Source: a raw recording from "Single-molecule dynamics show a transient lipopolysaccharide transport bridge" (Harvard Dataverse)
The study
The authors film bacteria (live Escherichia coli, inferred) with one dye-labelled subunit of the machine (LptA, B, C, D or E). By general knowledge, these proteins carry LPS from the inner to the outer membrane. Fast recordings serve tracking; slower ones, like this, serve spot lifetimes. Other recordings test arabinose-induced LptC variants or LpxC inhibition.

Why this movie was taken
It is one of several lifetime recordings of LptC, the inner-membrane-anchored subunit, in untreated cells. Grey is labelled LptC (tag and dye unknown). TIRF lights only the side of each cell next to the coverslip; cell outlines are not shown. There is no recorded stimulus. Exposures are 500 ms, 0.50 s apart; these 150 frames (0 to 74.8 s) begin a 400-frame, 200 s recording. The single panel is a spot-rich 30.7 µm crop, enlarged 2x (0.080 µm per pixel), lightly smoothed, with a static background subtracted, fixed contrast, and no bleach or drift correction. The brightest objects saturate. Spots are diffraction-limited and can also vanish by bleaching, blinking or leaving the lit zone; some may be dye on the glass. Brightness and counts are not comparable between movies.

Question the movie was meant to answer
How long do individual LptC spots stay visible in one place in untreated cells?

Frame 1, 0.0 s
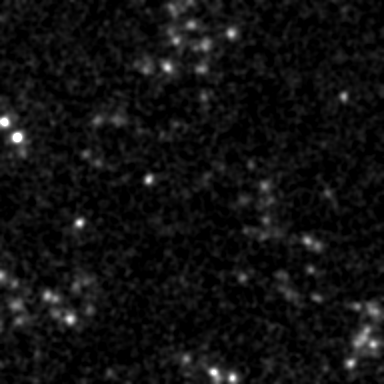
E. coli builds its outer leaflet by moving LPS across the periplasm on a protein bridge. From other work, the ATPase LptB2FG extracts LPS from the inner membrane and passes it through LptC to periplasmic LptA, and on to LptD/E in the outer membrane. LptC is held in the inner membrane by a single helix that associates with LptFG, and its periplasmic domain docks LptA. A complete bridge should therefore tether LptC to a nearly immobile outer-membrane partner, while unbridged LptC should diffuse. The 500 ms exposure exploits this: a wandering molecule smears over much of a cell, whereas a held one stays a sharp spot, so spot lifetime should report how long LptC stays held, limited by bleaching.

At the start, many LptC molecules already appear confined, as compact spots gathered in several patches a few micrometres across, probably individual cells or small groups. Fainter, elongated haze between spots in some patches may be mobile LptC, or overlapping and out-of-focus molecules. Spots differ in brightness, so some may hold more than one dye; the saturated pair and isolated bright points could equally be dye on glass. One frame cannot show how long any spot persists, nor whether a held LptC is in a working bridge.

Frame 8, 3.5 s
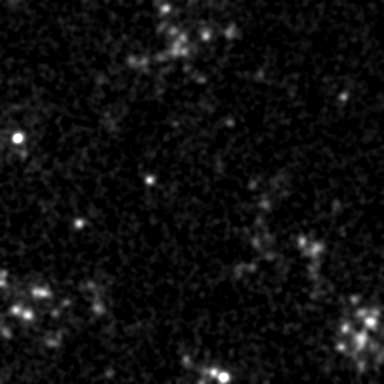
Most LptC in the patches is not held for long: the spot pattern there is largely redrawn from one exposure to the next, with short streaks among the points. This fits LptC diffusing in the inner membrane and pausing only briefly, though blinking and movement out of the lit zone add to the turnover. My earlier reading of many molecules as confined was therefore too strong, since a compact spot in one exposure can be a passing molecule.

A few stay longer. In the dense patch at lower right, one spot keeps its place until 3.0 s and is gone by 3.5 s; a brighter neighbour holds from about 1.0 to 2.5 s. These may be LptC caught in bridges, but release and bleaching look alike here.

The isolated points outside the patches barely move, as dye on glass would. One of the saturated pair vanishes between 2.5 and 3.0 s, probably by bleaching or blinking.

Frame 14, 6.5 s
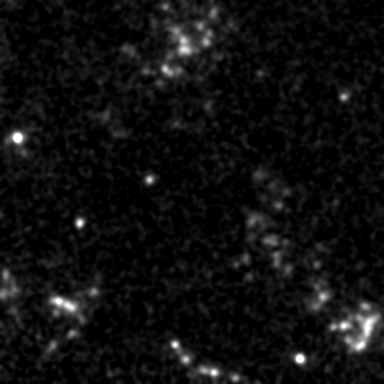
LptC splits more clearly into two behaviours here. In the upper and right-hand patches most molecules keep redrawing as streaks and haze, as expected for diffusion in the inner membrane, while along the curved row of spots at the bottom edge some stay put. One spot there holds its place through the whole 3 s, another from 5.0 to 6.5 s. Their bright neighbour dims at 4.5 s and is gone by 5.0 s, through bleaching, blinking or release. The row probably follows a cell, so the lasting spots are candidates for LptC held in bridges, though dye on the glass is not excluded.

In the lower-left patch, a bright spot persists from about 4.0 to 5.5 s while creeping 0.3–0.4 µm, then fades by 6.0 s. The isolated glass-like points do not shift, so this is not stage drift; slow LptC or a cell wobbling are both possible.

A very bright point appears outside the right-hand patch only at 6.5 s, too late to assess its lifetime.

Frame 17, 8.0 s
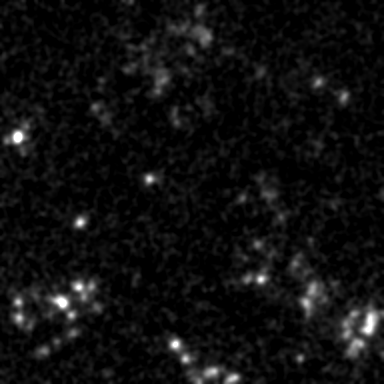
LptC in the same cells continues to divide between brief pauses and longer holds. Two spots at one end of the bottom row keep their places from 6.5 to 8.0 s, so they remain the best candidates for LptC held in a bridge. Their neighbours farther along shift and rearrange. In the upper patch, LptC is smeared into haze by 8.0 s, as expected for mobile molecules.

The right-hand patch shows intermediate holds: one spot stays within about 0.2 µm from 6.5 to 7.5 s, then gives way to two elongated smears nearby at 8.0 s. That could be LptC released back into diffusion, but bleaching while other molecules pass would look the same. Another spot holds for only the last two exposures, too few to call it captured.

The very bright point outside the patch stays fixed through 7.5 s and is only a faint remnant at 8.0 s. Such an abrupt loss in an isolated place fits dye on glass bleaching or blinking, so it should not count toward LptC lifetimes.

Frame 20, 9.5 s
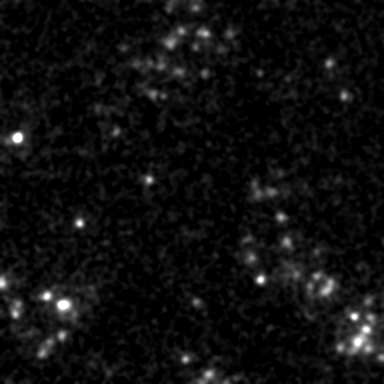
LptC keeps exchanging between roaming and held states, with holds now starting and ending inside the same patches. In the lower-right patch, LptC makes long streaks at 8.0 and 8.5 s, then two sharp spots appear at 9.0 s and keep their places at 9.5 s. That could be diffusing LptC caught by partners, but two exposures are too few to call it capture. Just up and to the left, smears, points and a ring of spots follow one another, as expected for mobile molecules.

In the right-hand patch, one bright spot stays put from 8.0 to 9.5 s while its close neighbour fades and is gone by the end. One of the two bottom-row candidates likewise dims at 8.5 s and is lost by 9.0 s. Its partner has occupied one site since 0.0 s, missing only the 6.0 s exposure and brighter after it, as a blink or a second LptC arriving at the same place would look. Losing one of a close pair argues against a local focus change, but not against bleaching.

The upper patch is not purely mobile, as I implied: two spots stay within about 0.3 µm from 8.5 to 9.5 s.

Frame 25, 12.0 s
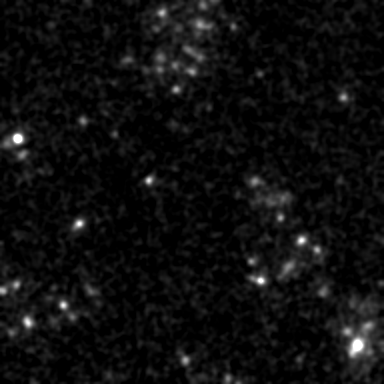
LptC holds now reach several seconds while mobile LptC keeps mixing around them. In the right-hand patch, the spot first noted at 8.0 s is still in place at 12.0 s, at least 4 s, and a fainter one keeps its position from 9.5 s onward. Beside them, the ring of spots breaks into shifting points and haze. In the lower-left patch one spot likewise stays fixed throughout while its neighbours rearrange. Such fixed molecules among moving ones fit LptC held by a near-immobile partner, though dye on the glass under a cell could look alike.

In the lower-right patch, two sharp spots, probably the pair from 9.0 s, hold through 11.0 s and dim at 11.5 s. By 12.0 s one is gone and only a weak smear lies near the other. These holds therefore outlast brief pauses, but release and bleaching remain inseparable. The saturated focus beside them changes shape, suggesting several LptC.

The upper patch still redraws almost completely between exposures, as expected for diffusion.

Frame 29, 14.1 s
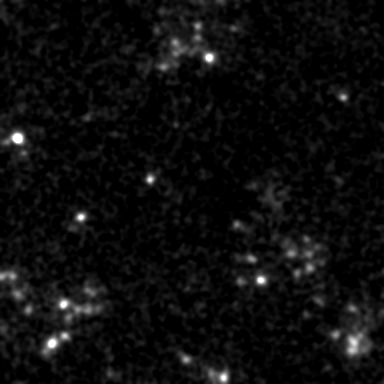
LptC still divides into held and roaming molecules, and a hold can outlast nearly everything around it. In the right-hand patch one bright spot, probably the one followed since 8.0 s, keeps its place to 14.1 s, about 6 s in all, while the next-brightest blurs away by 13.1 s. In the lower-left patch one spot stays fixed throughout as neighbouring streaks and points are redrawn each exposure, as expected for LptC diffusing past a held molecule.

Below it, a spot appears faintly at 12.6 s, is missing at 13.1 s, then returns within about 0.3 µm and brightens by 14.1 s. Blinking or different LptC visiting one site would both do this, so a single disappearance need not mean release.

The saturated lower-right focus dims into two lobes, probably several LptC bleaching or separating.

The isolated point above the lower-left patch steps about 0.5 µm between 13.6 and 14.1 s and is as bright as before. The side lobe it carried beforehand points the other way, so a lobe simply dimming does not explain the step. One dye going dark as another lights would, and so would a loosely attached molecule shifting; my single-fixed-dye reading no longer fits it well.

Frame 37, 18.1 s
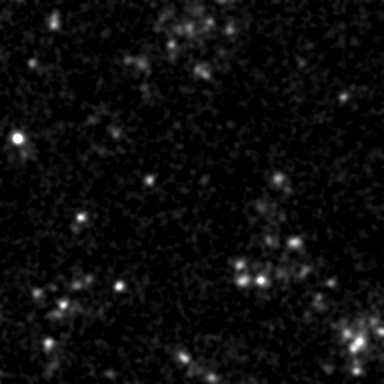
LptC held in place now spans a wide range of lifetimes within the same patches. In the right-hand patch the molecule followed since about 8.0 s is still fixed, roughly 10 s in all. Nearby, a spot settles at about 15.6 s, stays within a few tenths of a micrometre to 16.6 s, and is gone by 17.6 s, while the LptC around it keeps redrawing as points and haze. The longest hold fits a bridge to the outer membrane, but dye on the glass remains possible.

The upper patch also holds LptC: one spot keeps its site from 14.1 to 16.6 s, then is lost. At the edge of the lower-left patch, a spot appears abruptly at 14.6 s and does not move through 18.1 s, as capture, unblinking or dye landing on glass would look. The site below nearly vanishes at 17.6 s and returns at 18.1 s, again favouring blinking or repeat visits.

The lower-right focus rebrightens into changing streaks and lobes, so simple bleaching does not explain its earlier dimming; several mobile LptC overlapping is likelier.

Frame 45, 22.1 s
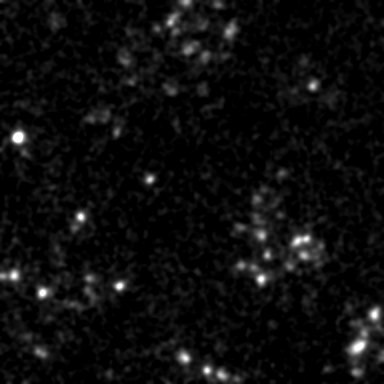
LptC in the right-hand patch now shows the contrast between holding and passing most starkly. The molecule followed since about 8.0 s is still in place at 22.1 s, some 14 s in all, while the LptC around it is rearranged in every exposure. At the patch's lower edge another LptC appears to be held from 19.6 to 20.6 s, then is gone by 21.6 s. Several isolated dyes stay lit throughout, so bleaching alone probably does not explain so many one-second disappearances; movement and blinking must contribute.

New holds also begin. One LptC in the lower-left patch stays put from 20.1 to 22.1 s, while its bright neighbour fades around 20.6 s. One in the bottom row keeps its place over the same two seconds. These fit capture by a slow partner, though a working bridge remains a guess.

The lower-right focus spreads into a streaky haze at 18.6 s, then regathers into changing spots, supporting several mobile LptC rather than one stable assembly.

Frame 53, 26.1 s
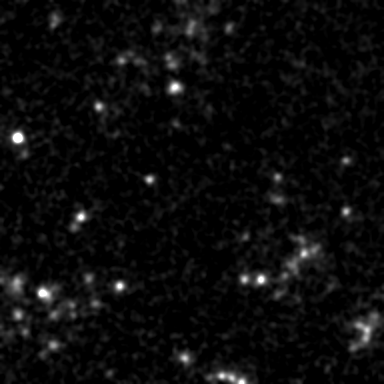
LptC keeps cycling through short holds while a few molecules outlast the window. In the right-hand patch the molecule followed since about 8.0 s is still in place, now some 18 s, and another LptC settles beside it by 25.6 s. At that patch's left edge, a bright spot appears by 23.6 s, holds to 24.6 s, and is gone by 25.6 s. Its shifting, fainter neighbours come and go with it, so movement into and out of the lit zone, perhaps by the cell itself, competes with capture and release here.

In the lower-right focus, one LptC spot stays nearly fixed until 24.6 s. By 25.6 s the focus is a streak roughly 3 µm long, then a dimmer branched tangle, probably several LptC spreading along a cell's membrane.

In the bottom row, one LptC remains fixed throughout, whereas its neighbour holds to 24.1 s before smearing into a shifting chain. The lit isolated pair at far right appears too late to assess.

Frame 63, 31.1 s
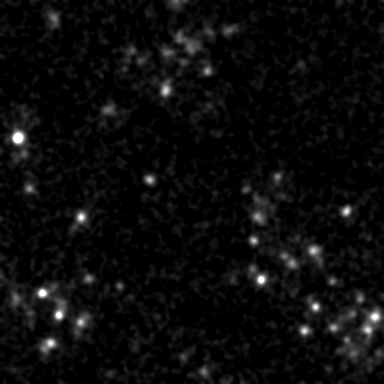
In the right-hand patch the molecule followed since about 8.0 s is still held at 31.1 s, some 23 s in all. That is far beyond the pauses around it, and fits either a stable bridge or dye on the glass. The LptC that settled beside it dims at 27.6 s, recovers by 28.6 s, then fades. That pattern suits blinking or repeat visits better than one clean release.

Two new holds start between this patch and the lower-right focus. One LptC appears within a single exposure at 28.1 s and keeps its site to 31.1 s; another starts at 29.1 s. Meanwhile LptC in the focus shifts from tangle to haze to separate points. These are good capture candidates, though unblinking would look the same.

The bottom-row chain breaks up by 27.6 s. The fixed spot near it loses over a third of its brightness and recentres about 0.3 µm away, but then stays steady to 30.6 s. One of two neighbouring LptC leaving or bleaching would do this, so that long hold was probably shared by two molecules.

The bright isolated point beside the lower-left patch falls within one exposure at 27.1 s to about a third of its brightness, then stays at that level. Loss of one of several dyes at one spot would produce this, and it shows bleaching-like steps away from the patches.

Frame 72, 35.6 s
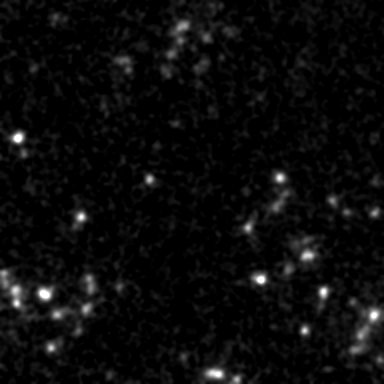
The longest LptC hold continues: the right-hand-patch molecule followed since about 8.0 s is still in place at 35.6 s, now some 27 s, although dye on the glass is not excluded. Of the two capture candidates that began near the lower-right focus, one has left its site by 32.1 s while the other stays fixed throughout, so similar starts can have different lifetimes.

Between them, LptC sharpens at one site from 32.1 to 33.1 s. A neighbour holds there only at 32.6 and 33.1 s before mobile haze replaces it, while the first site stays lit but elongated, probably because several LptC overlap.

In the focus, a spot steady to 32.6 s fades by 34.1 s; a streak crosses nearby at 35.1 s, and the site is bright again at 35.6 s. Repeat visits or blinking would both do this.

Bright LptC reappears in the bottom row, briefly at 32.1–32.6 s and elsewhere by 35.1 s, consistent with a cell re-entering the lit zone.

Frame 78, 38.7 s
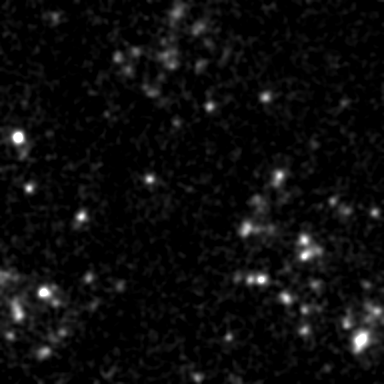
LptC holds continue to end at very different times, even close together. The longest, at the right-hand-patch site followed since about 8.0 s, is still lit and undimmed at 38.7 s, now about 31 s, while a fainter LptC comes and goes 0.7–0.8 µm beside it. About 4 µm away, the site that sharpened at 32.1 s has stayed occupied. It is elongated or two-lobed through 38.7 s, as several overlapping LptC would look.

Between this patch and the lower-right focus, the surviving capture candidate has stayed fixed since 28.1 s, over 10 s, while a brighter LptC just above it gains a neighbour at 36.1 s, dims and is gone by 37.1 s. In the lower-left patch another LptC has kept one place since about 20 s as its neighbours are redrawn, so long holds are not confined to one patch.

In the focus, LptC spreads into parallel streaks at 36.6 s, forms a line 3–4 µm long at 37.7 s, then concentrates at one end. Several molecules moving along a cell and overlapping there would explain this better than one complex.

Outside the patches, one point appears at 36.6 s and stays fixed. A dye landing on the glass or unblinking could do that, and would mimic capture.

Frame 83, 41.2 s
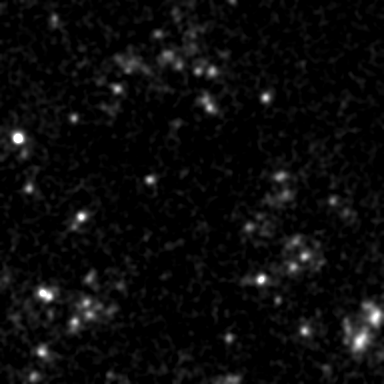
LptC in the right-hand patch now shows two long holds about 4 µm apart with mobile molecules between them. The molecule followed since about 8.0 s is still in place and undimmed at 41.2 s, some 33 s in all; only its faint companion, 0.8 µm away from 38.7 to 40.2 s, is lost by then. The other site, occupied without a gap since 32.1 s, sheds its extra lobes by 39.7 s and stays sharp while a ring of points forms around it. One LptC may have been held there all along while others overlapped it, but molecules replacing one another would look alike.

At 40.2 s a streak about 2.5 µm long leads from the first site toward the second, as expected for LptC diffusing past held molecules. The capture candidate nearer the lower-right focus stays fixed as well, 13 s after it appeared.

In the lower-right focus, LptC disperses at 40.2 s, then forms a streak and two lobes. A bottom-row spot lasts only from 39.7 to 40.7 s. Such brief stays beside the long ones are not set by a shared focus change, since the neighbouring holds remain lit.

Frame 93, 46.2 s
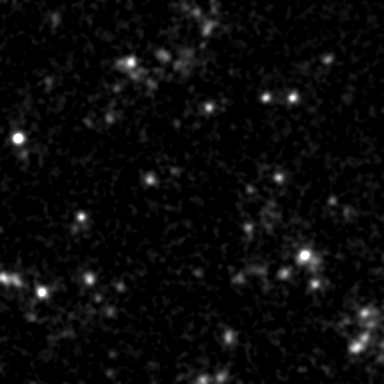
The longest LptC hold so far ends within one exposure. The right-hand-patch molecule followed since about 8.0 s is undimmed at 41.2 s and gone at 41.7 s, after some 34 s, and its site stays empty to 46.2 s. Neighbouring fixed spots remain lit, so focus is not the cause. A short chain of LptC lies nearby at 42.2 s, as release into diffusion could leave, but bleaching while other molecules pass would look the same.

The spot at the centre of the ring seen at 41.2 s keeps its place to 46.2 s, yet dims slightly around 43.7–44.7 s and is brightest near the end. Passing LptC overlapping a held one, or successive LptC visiting the same partner, would both do this, so its duration is probably not a clean single-molecule lifetime. Toward the lower-right focus, the capture candidate that appeared at 28.1 s also vanishes in one step after 43.2 s, giving a clean hold of about 15 s.

In the focus, LptC lines up as a streak at 45.2 s, again suggesting several molecules moving in a cell. Outside the patches, a new point appears by 43.7 s and never moves, as dye on glass would. In the lower-left patch, the two-lobed spot ends as one point, probably after losing one dye.

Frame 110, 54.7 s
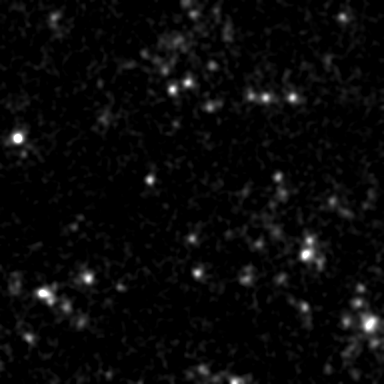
In the right-hand patch, LptC keeps occupying one site while its brightness and company change. The site that has not gone dark since 32.1 s stays within about 0.2 µm to 54.7 s, yet it goes from saturated to a dim, lobed cluster at 49.2 s, is a lone sharp spot by 51.7 s, and brightens again with neighbours beside it. A held LptC overlapped by passing ones would do this, as would successive visits to a fixed partner. Below it, another held LptC is gone by 49.2 s.

In the lower-right focus, one site dims and recovers but stays occupied to 53.2 s, when a chain of LptC about 4 µm long extends from it. By 54.7 s it is empty and LptC concentrates about 2 µm away, perhaps redistributing along a cell.

A spot at the edge of the lower-left patch dims at 53.2 s without going dark and is bright again in place at 54.7 s, so molecules probably overlap there. The main lower-left hold, in place since about 20 s, stays lit. Outside the patches, the isolated point that stepped at 14.1 s is lost between 50.2 and 50.7 s, while a faint fixed point brightens by 50.2 s and persists. Bleaching and unblinking of glass-bound dye probably explain both, and would mimic release and capture.

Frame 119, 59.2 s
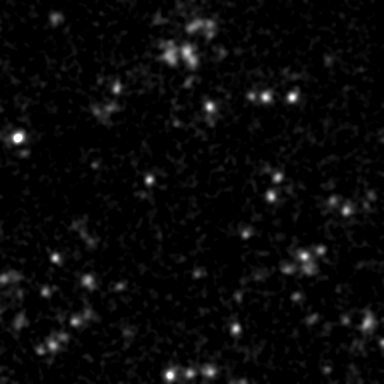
A long LptC hold in the lower-left patch ends: the spot in place since about 20 s is bright to 57.2 s, some 37 s in all, and absent at 57.7 s. A dimmer spot about 0.3 µm away at 58.2 s is centred on the old site by 58.7 s. Blinking, or another LptC visiting the same place, could produce this.

LptC at the right-hand-patch site occupied since 32.1 s is still held at 59.2 s, about 27 s. It is saturated until 55.7 s, drops by 56.2 s and then stays a dimmer sharp spot within about 0.2 µm, while haze and points are redrawn around it. That fits one held LptC outlasting overlapping molecules that moved away or bleached, although successive visits remain possible. A neighbour holds only from about 57.2 to 58.2 s. It lies within about 0.2 µm of the site vacated at 41.7 s, so one place may capture LptC more than once.

In the lower-right focus, LptC spreads into haze at 56.2 s, then forms a chain by 57.7–58.2 s, again as several molecules redistributing along a cell would.

Beside the upper patch, one of a close pair keeps its site to 57.7 s before fading, while a fixed spot about 2.5 µm away, lit for many seconds already, dims at 55.2–55.7 s and recovers at 56.2 s, as a blinking dye would. Below the patches, a point appears at 56.2 s and never moves, so unblinking or glass-bound dye competes with capture.

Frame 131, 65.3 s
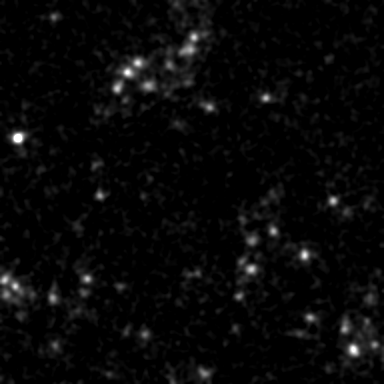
LptC in the right-hand patch again separates one long hold from shorter ones. The site that has been lit in every exposure since 32.1 s is still occupied at 65.3 s, about 33 s, and stays in place. A second LptC sits about 1 µm away at 60.2–64.3 s, when the two belong to a chain roughly 5 µm long. By 65.3 s only the chain's two ends remain, so release, blinking or bleaching took the middle molecules, not a general focus loss. The far-end site was lit at 60.2 s, missing at 62.2 s and back by 63.3 s, as blinking or repeat visits would produce.

The upper patch now holds more LptC than before: after dissolving into haze, it shows three spots in a line from 63.3 to 65.3 s. One end site has been lit since 59.2 s; the other two may be new captures.

Two isolated, glass-like points fade out by 64.3 and 65.3 s without moving, one of them after being lit since 0.0 s. Bleaching or blinking therefore also cuts LptC holds short, but a dye here can survive over 60 s of exposure.

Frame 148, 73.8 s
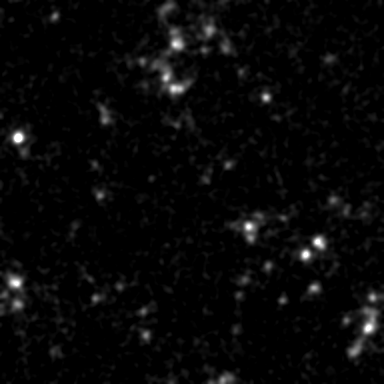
Several LptC holds end almost together while one persistent site survives. The right-hand-patch site lit since 32.1 s is still occupied at 73.8 s, about 42 s in all, though it dims around 70.8–71.3 s before rebrightening. A neighbour about 1 µm away keeps its place from 68.3 to 70.8 s and is gone by 71.3 s. A third LptC, fixed throughout 65.3–70.8 s, is lost by 71.8 s, while a new spot about 2 µm away from it begins to hold. At the edge of the lower-left patch, a site lit since about 17 s is also empty by 71.8 s, after about 54 s. The brightest isolated point does not dim then, so a field-wide focus change is unlikely. The losses may be coincidence, and release, blinking or bleaching could end any of them.

The three upper-patch spots were not equally held: the middle one outlasts its companions to 69.8 s, then leaves its site by 70.8 s. LptC there then forms changing haze and curved chains, as mobile molecules or a shifting cell would. In the lower-right focus, LptC alternates between streaks and aligned points, again suggesting several molecules moving along a cell.

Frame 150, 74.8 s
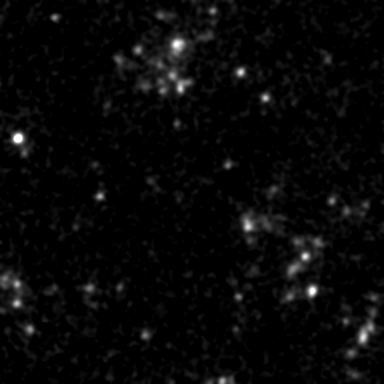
LptC ends this excerpt as it has behaved throughout, with held molecules among roaming ones. In the right-hand patch, two bright LptC spots about 1.5 µm apart keep their places to 74.3 s. By 74.8 s one has collapsed to weak light while the other, the site occupied since 32.1 s, stays sharp but dimmer, with a new smear beside it. The smear could be LptC released into diffusion, but bleaching or blinking while another molecule passes would look the same. Just below, a third spot brightens within about 0.3 µm, so capture or overlapping LptC is possible.

In the upper patch, one LptC stays fixed as the curved chain below it breaks into points, while the lower-right focus stretches into a streak and its brightest part shifts nearly 1 µm along it.

Overall, visible holds run from about a second to more than 30 s, and a few sites stay occupied for 40–50 s. The longest may combine several molecules or be dye on glass, and holds still lit now have unknown ends, so these are not bridge lifetimes.

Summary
E. coli carries LPS to its outer membrane over a protein bridge. From other work, LptC sits in the inner membrane by one helix, receives LPS from LptB2FG and docks LptA, which leads to LptD/E (PMC6744409, PMC9972910). Bridged LptC should be nearly immobile, while unbridged LptC should diffuse; another inner-membrane protein, TolA, slows in this way when linked to outer-membrane proteins (PMC5852019). Here both behaviours coexist for all 75 s. Most LptC in the patches is redrawn between exposures as streaks, haze and brief points (clear by 3.5 s). Some molecules hold for one to several seconds, such as the lower-right pair from 9.0 to about 11.5 s. A few sites last far longer: one in the right-hand patch from about 8.0 to 41.2 s, one in the lower-left patch from about 20 to 57.2 s, and another right-hand site from 32.1 s that is still occupied at 74.8 s. Most holds start and end independently, even between neighbours. Light from the patches falls by roughly 40%, mainly outside the upper patch, probably through bleaching. Bridge formation and release could underlie the holds, but LPS transport itself is not visible.

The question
Partly answered. Following every spot in the patches, about 60% of stays last one exposure, a quarter two or three, 13% about 2 s or longer and 4% at least 4 s. The cleanest hold appears and vanishes in single steps, from 28.1 to 43.2 s. Longer ones last about 34 s (right-hand, gone at 41.7 s), 37 s (lower-left, missing at 57.7 s) and over 42 s (32.1 s to the end, still lit); the last changes brightness, so it may be several molecules in turn. An isolated point lit from 0.0 to 63.8 s shows that some emitters survive long exposure, so bleaching alone probably does not cause the short holds. Blinking, glass-bound dye and holds cut off at 74.8 s keep these from being bridge lifetimes. In another untreated recording that shows cell bodies, spots lasting over 20 s lie both on cells and off them, so the longest stays here are not safely LptC.

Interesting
1. Some sites empty and refill in place (lower-left, 57.7–58.7 s; the right-hand site vacated at 41.7 s is lit again within about 0.2 µm at 57.2–58.2 s). Outer-membrane partners might capture successive LptC molecules; blinking or chance overlap is equally likely. Confidence: low. Two-colour imaging with LptD, plus blinking statistics from fixed cells, would test it.

2. Brief and very long holds sit side by side (right-hand patch, about 8.0–41.2 s). LptC may have at least two bound states, perhaps partial and complete bridges. Confidence: moderate for a mixture of durations, low for its cause. Lifetimes at several frame intervals, with docking-defective LptC and a dye-only control, would separate bleaching from release.

3. LptC repeatedly forms lines several micrometres long (lower-right, 37.7 and 53.2 s; right-hand patch, 60.2–64.3 s). Molecules could be spreading along a cell's membrane, or held sites could be aligned along it. Confidence: moderate that they trace cells. Membrane staining with faster tracking would distinguish these.

